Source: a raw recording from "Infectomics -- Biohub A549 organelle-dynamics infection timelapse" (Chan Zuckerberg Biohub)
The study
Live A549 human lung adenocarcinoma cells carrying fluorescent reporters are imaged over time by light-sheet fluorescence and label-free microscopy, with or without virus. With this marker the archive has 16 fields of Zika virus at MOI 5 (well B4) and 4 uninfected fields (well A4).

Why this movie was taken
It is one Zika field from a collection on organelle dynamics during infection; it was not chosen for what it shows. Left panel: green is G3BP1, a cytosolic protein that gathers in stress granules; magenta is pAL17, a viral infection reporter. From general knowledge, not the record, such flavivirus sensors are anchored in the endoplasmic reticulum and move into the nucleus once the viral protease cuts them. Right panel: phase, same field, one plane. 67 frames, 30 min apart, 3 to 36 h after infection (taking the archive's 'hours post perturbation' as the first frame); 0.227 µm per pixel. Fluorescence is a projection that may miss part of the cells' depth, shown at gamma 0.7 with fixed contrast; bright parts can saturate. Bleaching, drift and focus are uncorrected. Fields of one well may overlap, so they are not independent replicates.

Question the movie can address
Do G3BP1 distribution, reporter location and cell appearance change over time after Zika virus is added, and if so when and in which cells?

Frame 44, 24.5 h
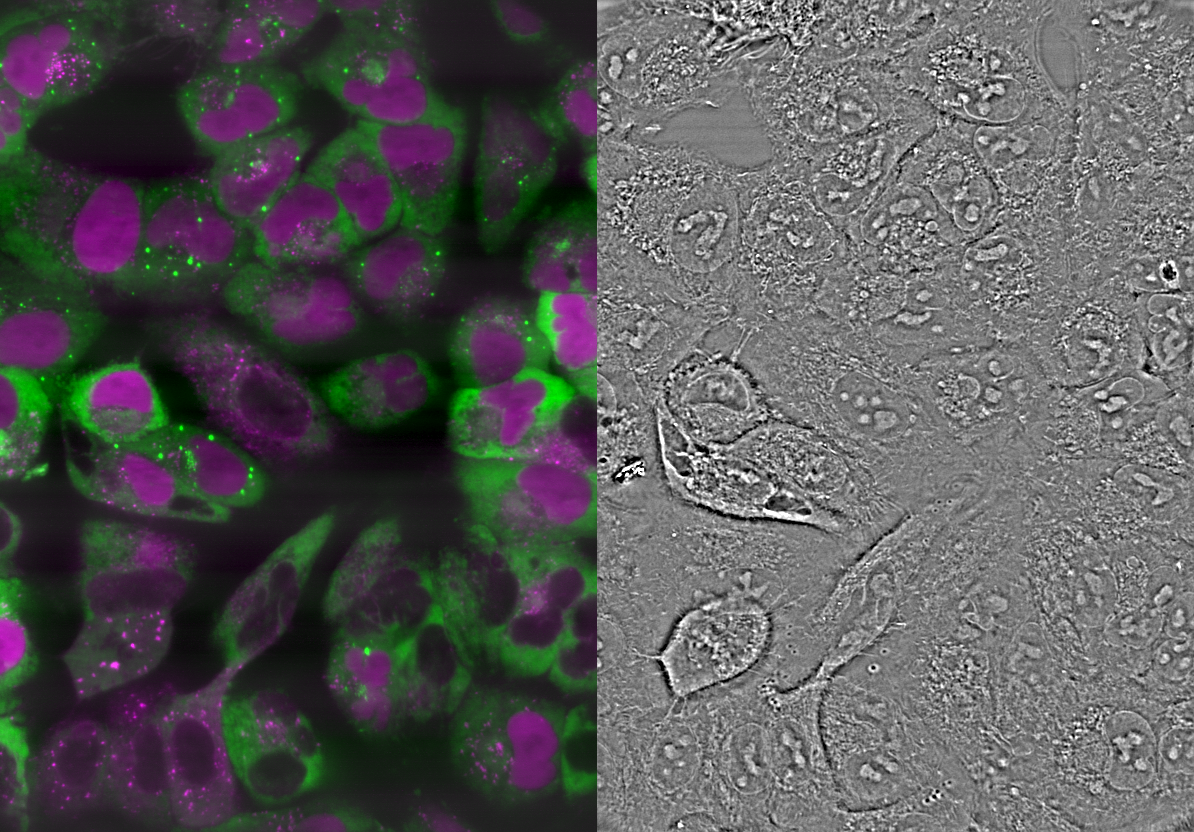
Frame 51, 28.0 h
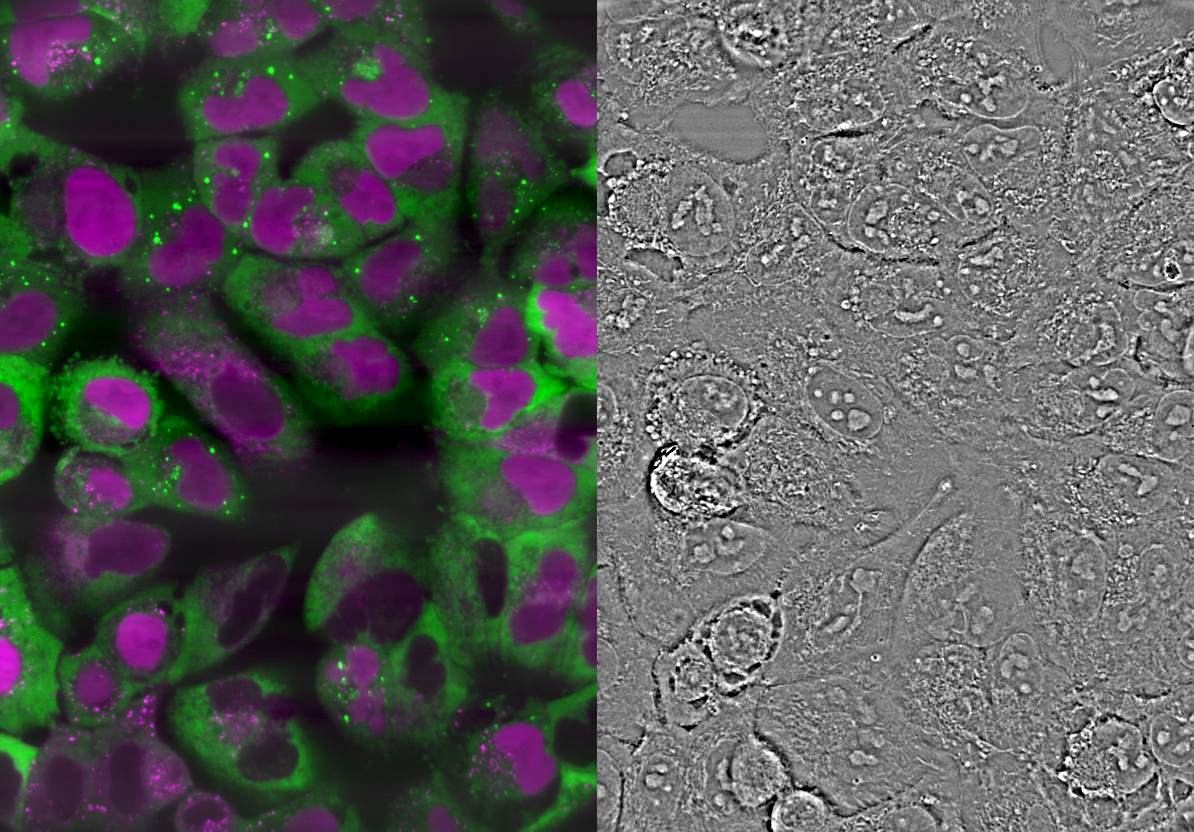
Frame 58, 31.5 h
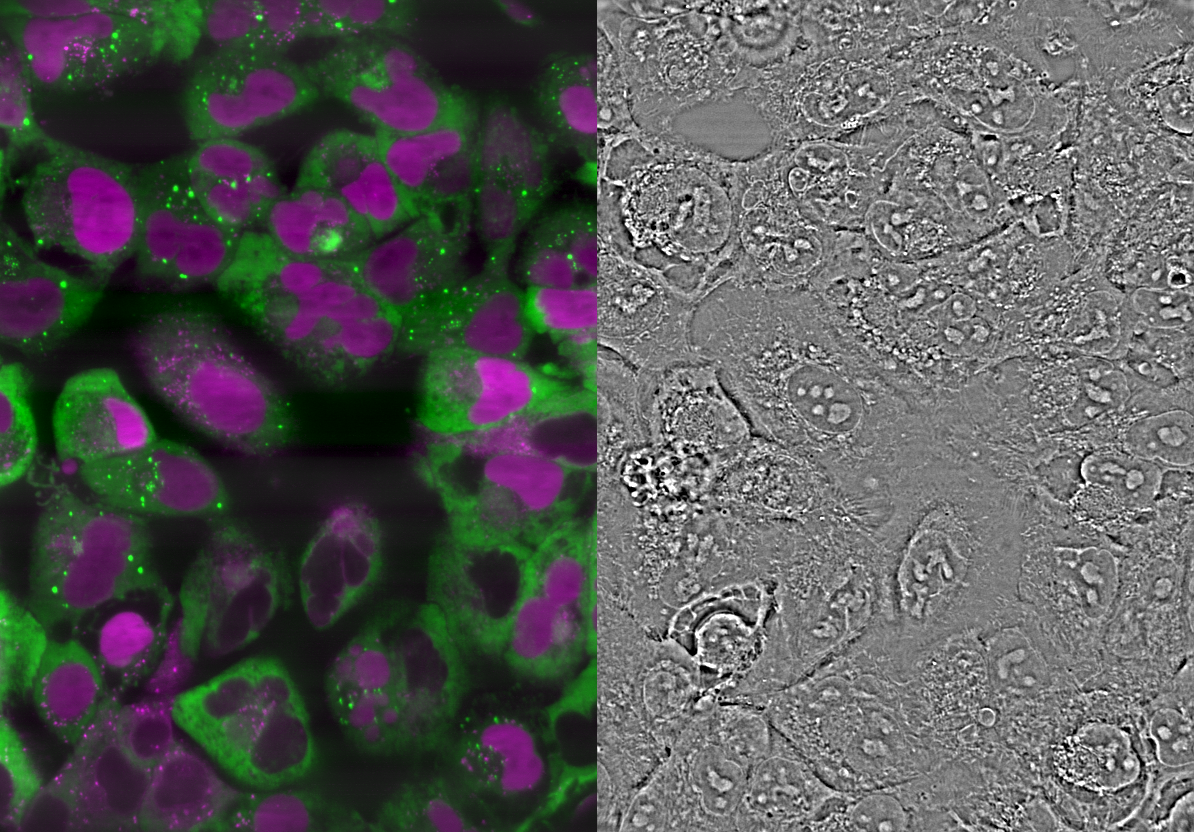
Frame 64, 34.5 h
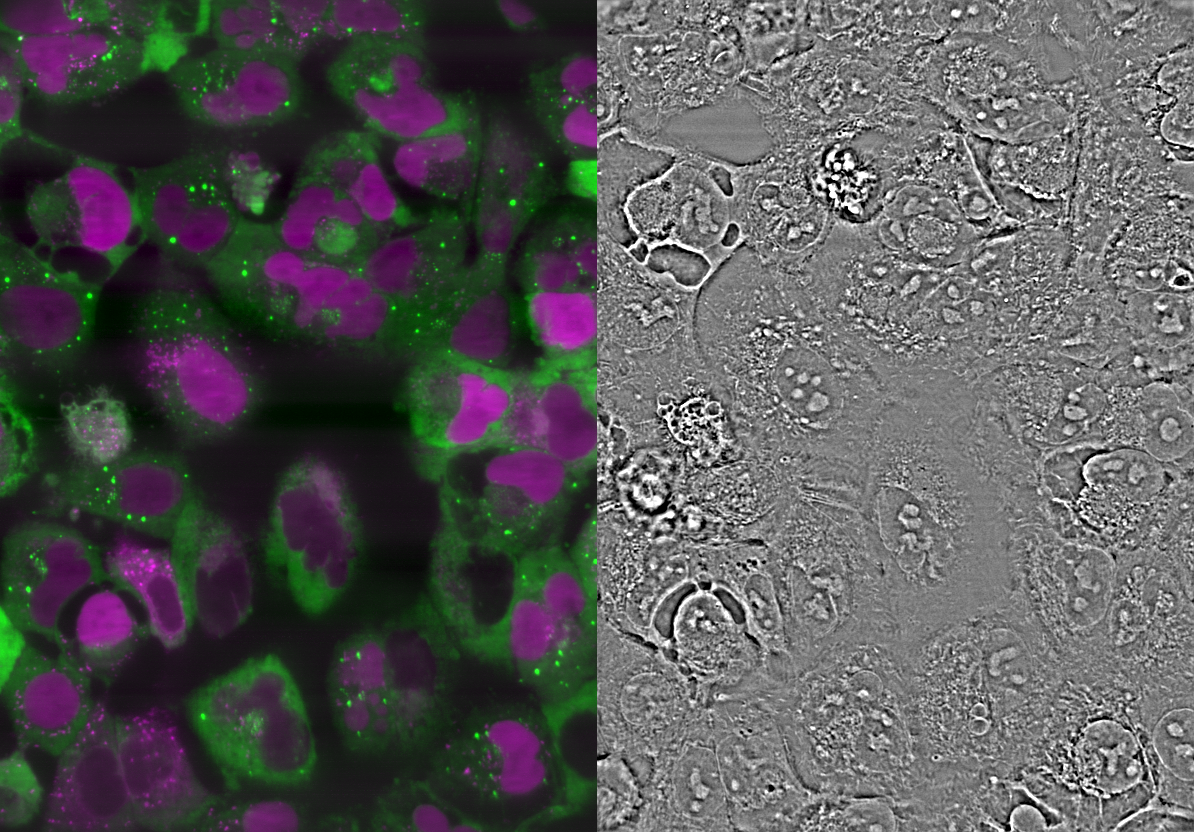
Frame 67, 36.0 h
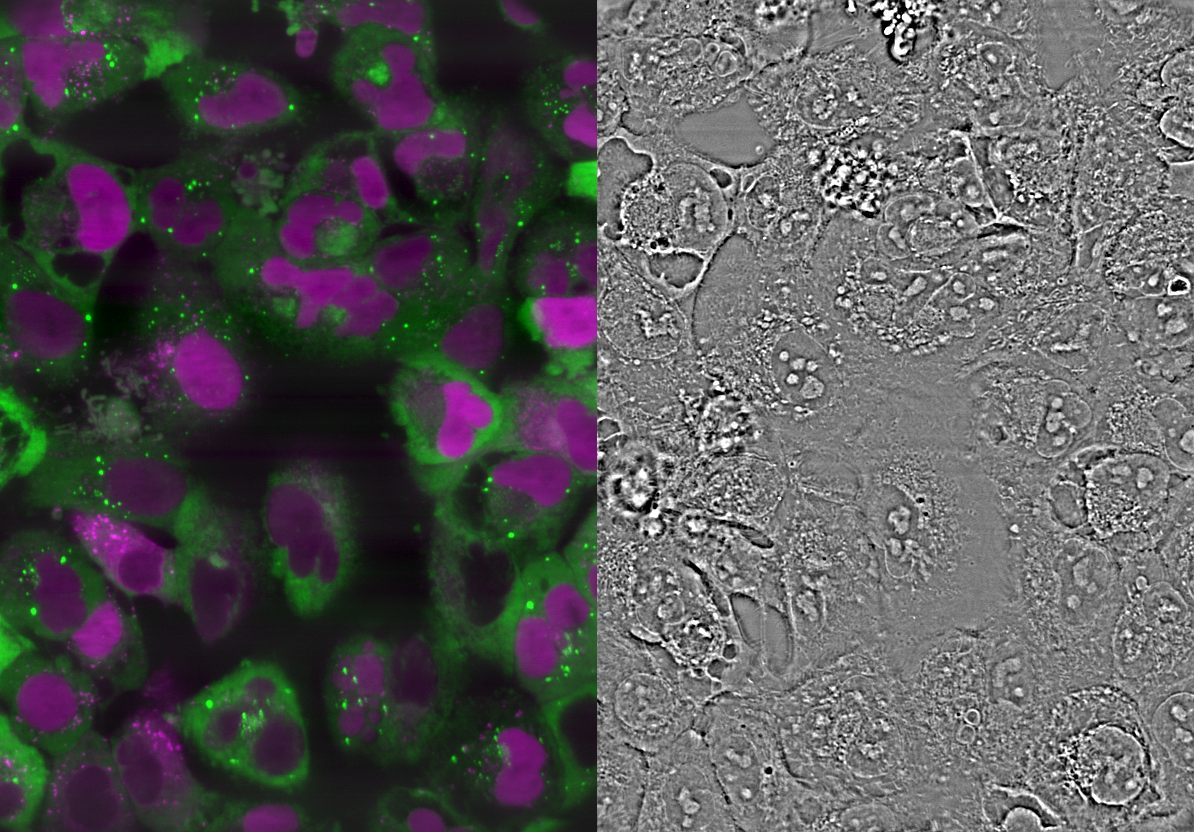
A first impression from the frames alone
Two cells with lobed nuclei appear to become one cell with a single clustered, multilobed nuclear mass. Seen: up to about 26.5–27.5 h there are two cells with separate lobed nuclei, a gap or border between them, and different G3BP1 levels (the right-hand cell is brighter). By 28–29 h their cytoplasm looks continuous. From 29 to 36 h the reporter-filled nuclei form one contiguous, flower-like cluster with no visible G3BP1 border, and G3BP1 looks nearly even around it. Inference: late cell fusion, or sisters re-merging long after cytokinesis. Syncytium formation is not the usual Zika outcome in epithelial lines, though viral envelope protein or membrane damage could promote it. Main alternative: one cell slides over or under the other, which a projection would show as one. The notes do not mention this event.

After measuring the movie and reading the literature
Zika-exposed sister cells appear to rejoin
In a culture given Zika virus, two sister lung cells that had been separate for about 16 hours lost the visible gap between them within 30 minutes and then looked like one cell with two touching nuclei; whether their membranes truly fused, and whether the virus caused it, could not be tested.

What could not be tested comes first. Membrane continuity needs the z-stack or a membrane marker, and neither was available. The one internal test of mixing, the nuclear reporter, does not support a merge at 28 h: the lower nucleus had already risen from 0.40 to 0.86 of the upper one before the border vanished, and ended at 0.67. The claim of virus-induced fusion rests on few events.

In 1 of 1 pair examined in the main movie, the described change is real. The cells are sisters from a mitosis at 11 h. For some 16 h they had separate outlines, with a G3BP1-poor gap and, just before the event, a dark phase edge on the lower cell. Between 27.5 and 28.0 h both disappeared. The lowest G3BP1 between the nuclei was 0.032-0.045 in 6 of 6 measured frames before and 0.142 after. One smooth outline formed, and the nuclei stayed together to 36 h. They touch; fusion of the nuclei is not shown.

Several results point the other way. G3BP1 near the two nuclei was already similar, so equalisation says nothing. It rose briefly in both at 28 h, as overlap would also make it do. Phase keeps a line between the nuclei, which may be their envelopes or a remaining membrane. Projection could therefore have produced the single outline, though the simultaneous loss of the edge in single-plane phase makes that less likely. I put true rejoining at 65%, overlap at 30%.

Merge-like events also occur in 2 of 3 other Zika fields. In B_4_000001 the two cells came from different divisions, and a G3BP1 step between them faded by eye over 33-36 h while granules appeared in the half that lacked them; yet a strong phase edge remains there. In B_4_002003 borders in a chain of cells disappeared twice. B_4_000000 showed none on four sampled frames. In 0 of 2 uninfected fields did I see a clear case, but 2 of 3 against 0 of 2 shows no difference, and uninfected fields hold multinucleate cells as well. The cause is untested.

The record has no paper and does not mention this. The nearest paper opened, PMC6071280, shows Zika envelope protein fusing insect cells, and a few acid-treated human 293T cells. An unopened paper, PMC10476378, reports dengue 3 syncytia in glioblastoma cells. What is left as new is the live timing of a candidate merge in a Zika-exposed A549 culture: a lead worth checking in the z-stack.

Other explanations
(a) Re-merging through a leftover division bridge. For: the pair are sisters and their nuclear reporter converged before the gap closed. Against: about 16 h with separate outlines; does not apply to the B_4_000001 pair. It is included in the 65% and may be half of it. (b) One cell sliding over or under the other, merged by the projection. For: transient G3BP1 rise at frame 51, reporter ratio back to 0.67, phase line kept between nuclei; in an uninfected field two cells lie nucleus to nucleus with only part of the border visible. Against: smooth single envelope from the first merged frame, and the phase edge, from one plane, goes at the same frame. About 30%. (c) Focus or drift: neighbouring borders and nucleoli stay sharp at frames 50-52. About 5%. (d) On cause: the line makes large multinucleate and lobed-nucleus cells without virus, so fusion may be unrelated to Zika.

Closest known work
Nearest opened: PMC6071280 (targeted passages). Zika E or prME made from baculovirus causes syncytia in insect Sf9 cells in mildly acid medium; E alone gave few syncytia in human 293T cells after pH 6.0 treatment; it calls syncytia a known flavivirus cytopathic effect. Same: Zika envelope can fuse whole cells. Differs: expressed protein and acid, not live infection of A549 cells at ordinary pH, and no time-lapse of a pair. Left as new: only the live timing of a candidate merge in a Zika-exposed A549 culture. Not opened, openings only: PMC10476378 (dengue 3 syncytia in human U251 glioblastoma cells), which narrows the novelty further; PMC3118360 (yellow fever E syncytia in insect cells); PMC4891019 (cytokinesis regression and multinucleate cells after chrysotile), relevant to rival (a).

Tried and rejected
Nuclear-reporter equalisation as a fusion clock: came out against, mostly complete before the border vanished and not kept afterwards. G3BP1 equalisation in the main pair: uninformative. Automatic split of the nuclei failed at frame 58 and for the B_4_000001 pair, so that step was judged by eye. A cluster of lobed nuclei in B_4_002003 kept its borders. The uninfected nucleus-to-nucleus pair kept part of its border to frame 67. Could not be run: z-stack borders, virtual membrane channel, blinded count of all 20 fields.

